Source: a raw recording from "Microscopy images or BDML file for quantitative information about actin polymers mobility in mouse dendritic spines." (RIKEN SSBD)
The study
The authors image cultured mouse hippocampal neurons before and after glutamate uncaging, a protocol for inducing structural long-term potentiation of spines, and ask how actin filaments affect the movement of large molecules inside spines.

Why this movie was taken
It is one short example from a set that pairs Tiam1 mutants with ADF/cofilin or control shRNA. This neuron (12-15 days in vitro) expresses ADF/cofilin shRNA, Tiam1QK-EGFP (a mutant of the Rac1 exchange factor Tiam1) and mCherry, a cell fill. Left: Tiam1QK-EGFP; middle: mCherry; right: merge, EGFP green, mCherry magenta. Channel identity is inferred. Each panel is 17.7 µm wide. Glutamate was uncaged at time 0; the target spine is not marked and pulse settings are unknown. There are six unevenly timed frames; the archive lists only -10, +1, +15 and +30 min, so exact times are unknown. By analogy with other series, frames 1-3 probably precede uncaging and frame 4 is about +1 min. Frames are probably maximum projections, so depth is lost. Black edges are probably drift-correction padding. Contrast is fixed per channel, without bleach correction; bright areas may be saturated.

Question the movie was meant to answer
With ADF/cofilin shRNA, do spine shape and the distribution of Tiam1QK-EGFP relative to the fill change after glutamate uncaging, and if so where and when?

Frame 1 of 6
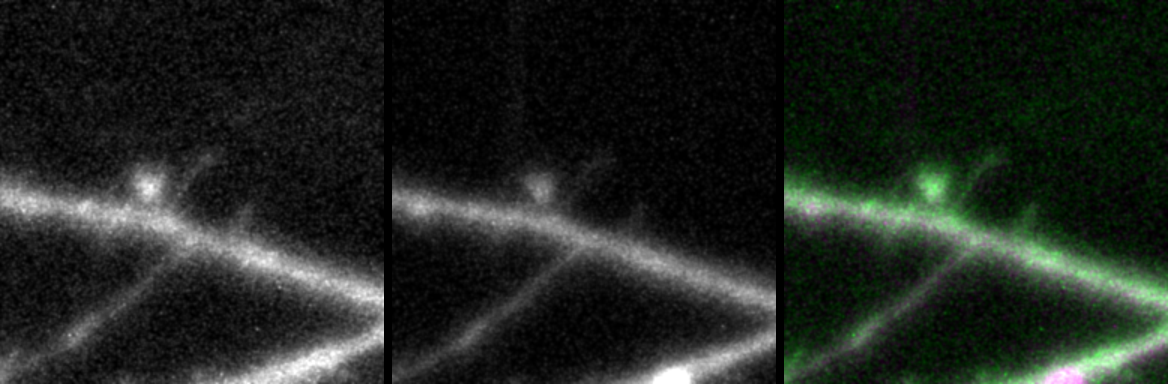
The neuron extends a dendrite studded with small protrusions, among them one rounded spine head that probably houses an excitatory synapse. Branched actin gives such a head its shape. In other work, glutamate opens NMDA receptors and calcium activates CaMKII, which binds Tiam1 and holds it active; Rac1 then drives actin assembly and the head enlarges. Cofilin severs and turns over filaments, and early in potentiation it also accumulates in the spine, so its knockdown should leave actin more stable and less easily remodelled. Uncaging will test whether the spine can still grow and gather Tiam1QK. The QK mutation probably disables Rac1 exchange, though the background does not say so.

This is probably the resting state. The spine head sits close to the shaft, its neck unresolved, and already holds Tiam1QK beyond what its volume predicts: Tiam1QK there matches or exceeds the shaft, whereas the mCherry fill is dimmer in the head than in the shaft. Binding to actin or postsynaptic scaffold could retain it. A thin, filopodium-like protrusion beside it and a short stub farther along carry little of either protein. A slender process, perhaps a crossing neurite, meets the dendrite from the other side.

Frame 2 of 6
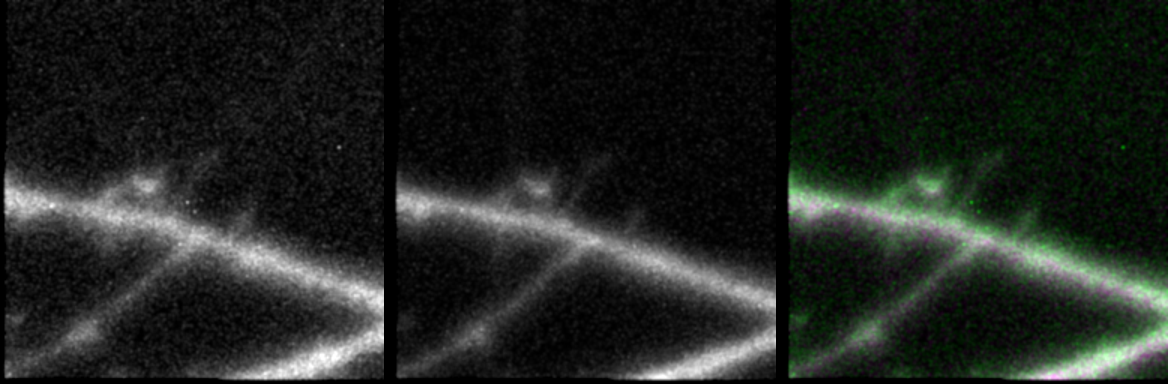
The spine reshapes on its own, if this is still the pre-uncaging period. Its compact, rounded head is now smaller and flatter, with a faint slanting extension joining it to the shaft on the side away from the filopodium. Both Tiam1QK and the mCherry fill trace this new outline, so the cytoplasm itself has changed shape. Actin in this spine therefore probably still rearranges despite ADF/cofilin knockdown, through residual cofilin or other turnover routes, although a tilt of the head could also contribute. Cultured hippocampal spines commonly grow and shrink over ten minutes without stimulation (PMC4237958).

Measured against the shaft, the head loses about 38% of its Tiam1QK and about 31% of its fill. Most of the Tiam1QK fall is therefore lost head volume, and only a small part could be bound protein leaving. The shaft keeps its Tiam1QK brightness, so bleaching does not explain the loss. Tiam1QK remains enriched in the head, and any later change must be judged against this unsteady baseline.

The filopodium and stub persist. The slender process has a somewhat more pronounced swelling in both channels, probably a local volume increase such as a varicosity.

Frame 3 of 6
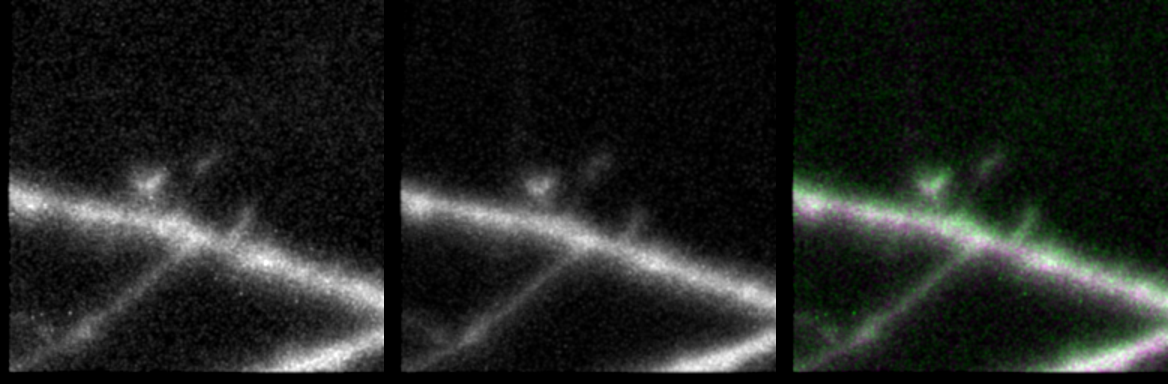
The dendrite's protrusions keep remodelling, still probably before uncaging. The spine head has lost the slanting extension to the shaft and now stands apart as a small, lopsided wedge, with one corner pointing toward the filopodium. Tiam1QK and the mCherry fill both show the new outline, so cytoplasm has withdrawn from the extension, or it has thinned or moved out of view. Relative to the shaft, the head regains neither protein, and the unresolved neck probably still connects it.

The filopodium has gathered volume toward its tip, which is now thicker in both channels while its base is barely visible; the stub looks longer and clearer. Such motility probably reflects local actin assembly and retraction, so ADF/cofilin knockdown has not frozen these protrusions. The slender process keeps its swelling at the same site, narrower than before, and a faint side strand now runs off from it, so the swelling may be a branch point or a small growth-cone-like enlargement. The merge shows a slight offset between channels, so Tiam1QK along the shaft's spine-bearing edge is not evidence of local recruitment.

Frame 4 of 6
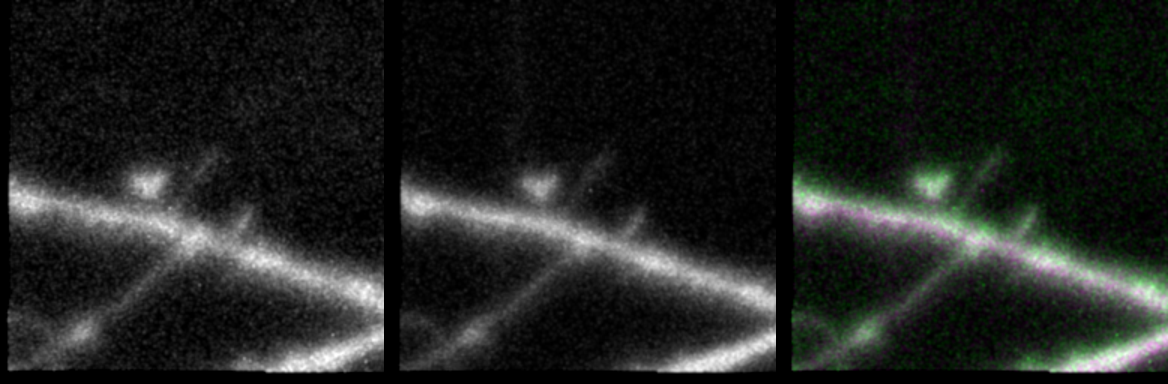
The spine head fills out again, and Tiam1QK rises with its volume. If glutamate was uncaged about a minute ago, this could be a weak start of structural potentiation. The lopsided wedge becomes a wider head, still notched, and both Tiam1QK and the mCherry fill in it rise by about 35% while the shaft does not brighten. Because the two rise together, the movie gives no sign that extra Tiam1QK is being captured by CaMKII or a scaffold; it enters in step with the cytoplasm. In a control-shRNA neuron of the same study, the spine that responds at the first frame after uncaging roughly doubles its fill and gains clearly more Tiam1QK than fill. The response here is much smaller and lacks that excess. The head only returns to about its frame 1 fill relative to the shaft, so spontaneous recovery or a change of tilt fits equally well.

The gain is not unique to this spine. The stub also lengthens and brightens in both channels, and the slender process's swelling enlarges with its side strand clearer. The filopodium loses its thickened tip and is now a thin, straighter process whose lower part shows again in the fill.

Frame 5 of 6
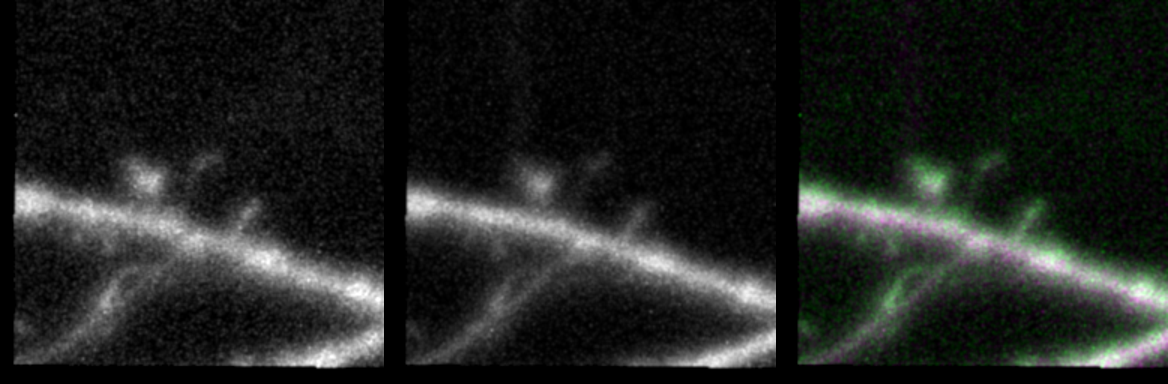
The spine head, probably about 15 minutes after uncaging, spreads and loses part of its recent gain. It sends a dimmer lobe up and away from the filopodium, while its main body stays compact beside the shaft. Tiam1QK and the mCherry fill both enter the lobe, so cytoplasm has been redistributed, probably by local actin assembly at the head's edge. The main body dims by about a sixth in Tiam1QK and a fifth in fill, and even head and lobe together hold slightly less of both, so the earlier filling has begun to reverse. Tiam1QK stays enriched over the fill much as before, which gives no sign of lasting recruitment. The change is comparable to the reshaping seen in earlier frames, and it does not establish potentiation.

The filopodium is now a short, curved distal segment with a faint base, and the stub has thickened, with more Tiam1QK and fill. Beside the slender process the swelling now lies about 2 µm closer to the dendrite, at the foot of a hooked strand seen in both channels, while its former site has slimmed and the earlier side strand survives only as a remnant. This is probably a side branch or growth-cone-like structure advancing along the process, which fits a moving swelling better than a fixed varicosity.

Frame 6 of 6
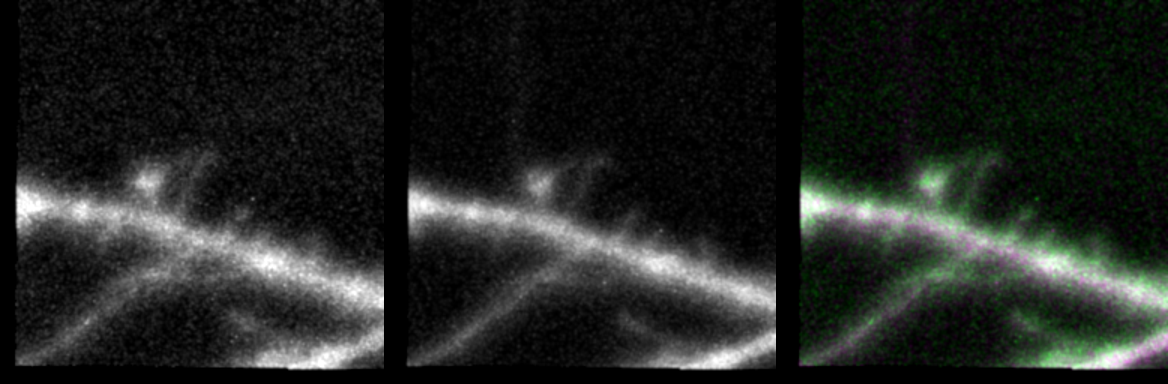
The spine ends, probably about 30 minutes after uncaging, without clear sustained enlargement. Its head has lost the side lobe and is again compact, with a faint bridge to the shaft that may be its neck. The mCherry fill shows the same loss, so cytoplasm has probably withdrawn as the actin supporting the lobe disassembled, or the lobe has tilted out of view. Relative to the shaft, the head's fill is within about a tenth of its flattened state in frames 2 and 3 and below frame 1, and Tiam1QK is enriched over the fill by about the same factor as then. That fits steady retention at the synapse better than lasting new recruitment. In other work, cofilin knockdown blocks long-term spine enlargement (PMC5011767), which agrees with this outcome, but a weak stimulus or a different target spine could also explain it.

Other protrusions keep turning over despite ADF/cofilin knockdown. The filopodium is again a long, thin process with a clearer base, and a faint strand now runs from the spine head toward its tip, either a new thin protrusion or processes overlapping in projection. The stub has shrunk to a faint remnant among low bumps on the shaft, and a short protrusion appears beside the neighbouring neurite. The slender process has lost its compact swelling and hooked strand, but it is thicker near its meeting with the dendrite, so the moving structure may have travelled on and spread out there.

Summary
A spine changes shape as branched actin assembles and disassembles in its head. In other work, glutamate drives calcium entry and CaMKII-Tiam1-Rac1 signalling to enlarge the head (PMC12658306), while ADF/cofilin turns filaments over. Here the head holds Tiam1QK beyond what the mCherry fill predicts from the start, probably through binding to actin or scaffold.

In frames 1-3, probably before uncaging, the head goes from round to flattened with a slanting extension, then to a detached-looking wedge. It loses about 30% of its fill relative to the shaft, with Tiam1QK falling only slightly more. In frame 4 (about +1 min) it widens, and fill and Tiam1QK both rise by about 35%. In frame 5 (about +15 min) it extends a side lobe containing both proteins while its main body dims. By frame 6 (about +30 min) the lobe is gone and the head is near its frame 2-3 level. The filopodium, stub and slender process also remodel throughout, so knockdown, if effective, has not frozen the cytoskeleton. Cytoplasm probably shifts as local actin turns over, though tilt may contribute.

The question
The movie answers partly. Spine shape changes, but Tiam1QK mostly follows the fill: in frame 4 the two rise in step, and both enter the lobe in frame 5. Relative to the fill, Tiam1QK in the head stays at roughly 1.3-1.4 times the shaft from frame 2 to frame 6. One control-shRNA neuron of the study, measured the same way, behaves differently: its responding spine roughly doubles its fill in frame 4, gains clearly more Tiam1QK than fill, loses that excess by frame 5, and stays somewhat enlarged in frame 6. So this knockdown neuron shows neither the large early swelling nor the brief Tiam1QK excess. That agrees with reports that cofilin knockdown blocks long-term enlargement (PMC5011767). However, changes of similar size occur between frames 1 and 3, so I cannot attribute frames 4-5 to glutamate. The target spine, exact times and knockdown level are unknown. One spine against one control cannot show whether ADF/cofilin loss, a weak stimulus or a different target prevented potentiation; the QK mutation alone is unlikely, because the control carries it too.

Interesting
1. The spine enriches Tiam1QK over the fill before stimulation, by about 1.5 times in frame 1 and 1.3 times in frames 2-3, and the control spine at rest is also near 1.3. Resting retention therefore seems not to need knockdown, whereas the extra capture after uncaging appears only in the control. ADF/cofilin-dependent actin remodelling may be needed to capture more. Confidence is moderate for the enrichment and low for the mechanism. Photobleaching recovery with EGFP alone and with binding-site mutants, normalised to the fill, in many marked target spines would test it.

2. The filopodium's tip stays in nearly the same place while its lower part fades (frames 3 and 5) and returns (frames 4 and 6). The tip may be anchored, perhaps to an axon, while cytoplasm redistributes along it. Confidence is low to moderate, because the shaft could leave focus. Volumetric imaging with membrane and presynaptic labels would test it.

3. The slender process has a swelling that stays in one place through frame 4, gaining a faint side strand in frames 3-4. In frame 5 the swelling lies about 2 µm closer to the dendrite, beside a hooked strand. In frame 6 both are gone, and the process is thicker near the dendrite. It could be a travelling varicosity or a passing growth cone. Confidence is moderate for the change and low for identity. Imaging every few seconds with axonal, microtubule and organelle markers would distinguish these.

